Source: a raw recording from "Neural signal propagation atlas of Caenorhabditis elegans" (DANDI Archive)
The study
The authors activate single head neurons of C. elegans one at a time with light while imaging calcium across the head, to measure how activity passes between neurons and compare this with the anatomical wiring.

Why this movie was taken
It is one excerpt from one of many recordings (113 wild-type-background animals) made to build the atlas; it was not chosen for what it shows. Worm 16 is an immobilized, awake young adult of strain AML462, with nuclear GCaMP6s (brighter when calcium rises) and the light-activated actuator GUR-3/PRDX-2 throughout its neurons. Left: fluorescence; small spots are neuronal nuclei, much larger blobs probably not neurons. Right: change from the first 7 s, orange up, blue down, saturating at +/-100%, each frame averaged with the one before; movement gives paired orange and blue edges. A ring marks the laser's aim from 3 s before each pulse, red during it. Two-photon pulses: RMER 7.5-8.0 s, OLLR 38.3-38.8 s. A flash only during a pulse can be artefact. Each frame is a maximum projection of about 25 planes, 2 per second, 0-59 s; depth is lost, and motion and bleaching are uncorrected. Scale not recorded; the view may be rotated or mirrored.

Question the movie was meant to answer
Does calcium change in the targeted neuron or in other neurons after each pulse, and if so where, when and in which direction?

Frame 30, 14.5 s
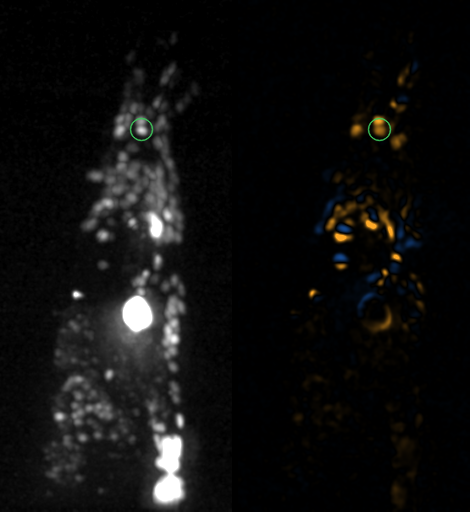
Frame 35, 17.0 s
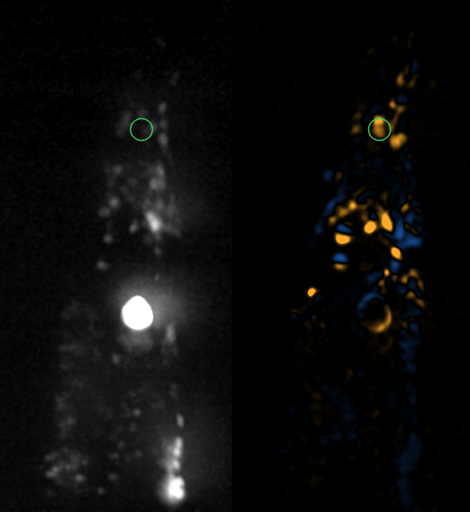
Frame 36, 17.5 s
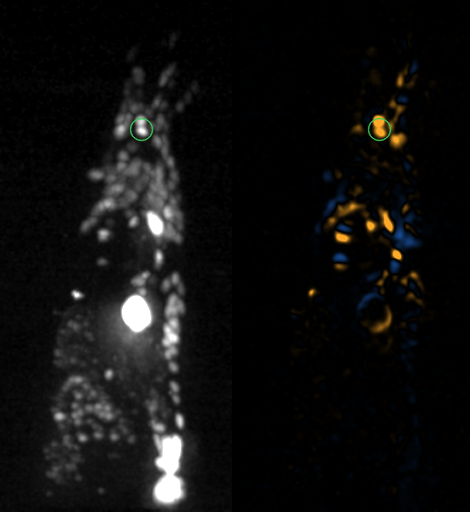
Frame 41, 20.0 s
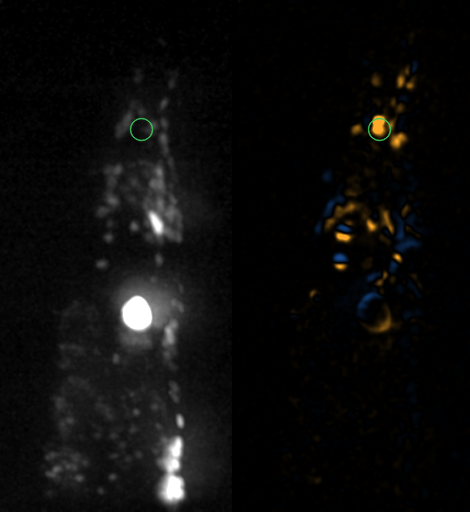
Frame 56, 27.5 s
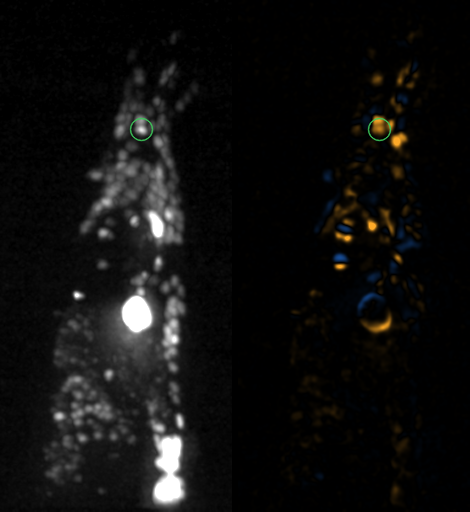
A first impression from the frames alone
Both targeted neurons rise four to six seconds after a half-second pulse and stay raised for many seconds. Frames: RMER rises from about 12.5 s and OLLR from about 44.5 s. Both build slowly, far outlast the pulse and form compact gains that do not follow the tissue movement. A motor neuron and a sensory neuron share nearly the same lag, although their surroundings behave differently. Established: nuclear GCaMP adds a lag of about a second or more, which does not easily account for four to six seconds. Inference: GUR-3/PRDX-2 works through a light- and peroxide-linked receptor, so a slowly building signalling step in the cell could set a common delay. Recurrent network input could prolong the rise. One trial each cannot exclude coincidence.

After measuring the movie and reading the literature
Laser-targeted neurons brighten several seconds after the pulse
Two worm neurons aimed at with a half-second laser pulse brightened slowly over the following 5 to 10 seconds and stayed bright, and 6 of 10 targeted pulses in five other worms did much the same, so this looks like the usual sluggish response of this light-activation system, whose cause was not tested here.

The controls that would identify a cause (no actuator, a fast opsin, cytoplasmic GCaMP) are not available here, so what follows shows a response and its timing, not its mechanism.

Both targeted cells brighten after their pulses, and the change is calcium-like: compact, long-lasting and without tissue shift. Only one sweep direction reaches these nuclei, so they are sampled once per second.

RMER rises steeply from 12.5 s and peaks near 17.5 s at about three times baseline. A smaller step just after the pulse is not established, because the cell had been equally bright at the clip's start (z 1.3). OLLR shows a small bump at its pulse (z 4.8), falls back, then climbs from about 4.6 s (3.2-5.3) and is half risen at 8 s. 'The same lag' therefore describes the steep phases at best. RMER is also not alone: 3 of 10 nearby nuclei rise, one of them before its steep phase. Network input or laser spread cannot be excluded in this trial.

The stronger test is across animals. Eight of 12 targeted pulses, in 5 of 6 worms, gave a clear late rise. The same cells did so at 0 of 48 sham times, and untargeted nuclei at 13 of 1816 sham events and 17 of 927 pulse events. Coincidence is a poor explanation. In the six clear responders of the other movies nothing was detectable 0.7-2.2 s after the pulse, and fitted onsets were 2.3-4.1 s. Against a general rule, four of 12 pulses failed the criterion: two weak, one already rising beforehand, one absent.

A slow step in GUR-3/PRDX-2 signalling fits these 8 events but is untested. Nuclear GCaMP6s delays every trace; half-rise times range from about 3 to 8.5 s; and native GUR-3 in the I2 neuron is described as giving a quasi-instantaneous response, with a different indicator and continuous light. The TWISP paper leaves the mechanism open between second messengers and a channel.

The source paper treats this response as its entry criterion, the autoresponse, and relates downstream activity to the target's own trace. I found no sentence giving its lag, but figures and supplement were unavailable. Projection could mix overlying nuclei into a trace but could not create a pulse-tied delay; the left panel is not time-averaged; the short clip hides OLLR's decay. The finding is a real and largely ordinary feature of the method. Lag measured across the full dataset, and against a fast opsin, would settle what sets it.

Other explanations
1. Network input drives RMER's steep phase. For: left nucleus rises from 9.5 s and two others start with RMER; 3 of 10 near nuclei pass. Against: in the other movies 0-1 near nuclei pass per pulse while targets still rise late. About 25% for RMER, 10% generally.
2. Laser spread to adjacent nuclei. For: near nuclei pass in 8 of 106 cases against 17 of 927 for all untargeted nuclei, an excess that network coupling would also give. It does not explain lag. The paper reports a neuron-sized spot, and no activation with the spot shifted 4 um in depth. About 15-20% for the nucleus above RMER.
3. Spontaneous activity. For: RMER was brighter at 0.5-1.5 s. Against: 0 of 48 same-cell shams. About 5% for both cells together; higher for either alone.
4. Motion, focus, bleaching, flash, display. Small shifts, compact blobs, long outlasting, bleaching of wrong sign. Under 3%.
5. Nuclear GCaMP lag alone. Contributes; about 10% as sole cause. Not testable here.

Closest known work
Nearest: PMC10632145 (opened in passages): same dataset and same autoresponse; the target's lag in seconds was not found stated. What is left as new is only that lag estimate in 8 clear events. PMC11228852, TWISP (opened): same strain, Fig. 8 caption describes traces of stimulated neurons; says GUR-3 transients have rise and fall times similar to odour-evoked ones, mechanism second messengers or channel; no lag found. PMC9521893 (opened in passages): I2 light response quasi-instantaneous, especially in posterior neurite, PHA soma slower and longer; differs by native receptors, GCaMP3, continuous blue light. It speaks against an inherently slow receptor. PMC4408612 (not openable). PMC10542313 (not opened, seen in search).

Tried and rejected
Could the processing have made it? Projection: depth is lost, so an overlying nucleus could add to RMER or OLLR, most plausibly the cell above RMER; it cannot make a lag tied to the pulse in 8 of 12 events. Averaging: all measurements use the left panel, which is not averaged with the previous frame; 3-plane and 1 px smoothing acts within a sweep and cannot shift seconds. Excerpting: the record says clips were not chosen for what they show, but a 59 s clip hides OLLR's decay and leaves only 7 s of first baseline; the six clips offered are a small sample. Laser flash: none in RMER at its pulse frame, background rose about 0.4 counts; brief pulse-frame flashes in other movies excluded from the fits. Odd frames could not replicate the main movie. Ring spans about 9-13 px; 3 px target ROIs are clear, the cell above RMER lies near the ring, so its absolute level is approximate. RMER's single-ramp onset is ambiguous. Rejected: identical lag in both cells; RMER's early step as established. Neighbours were not named. Searches found no stated lag.

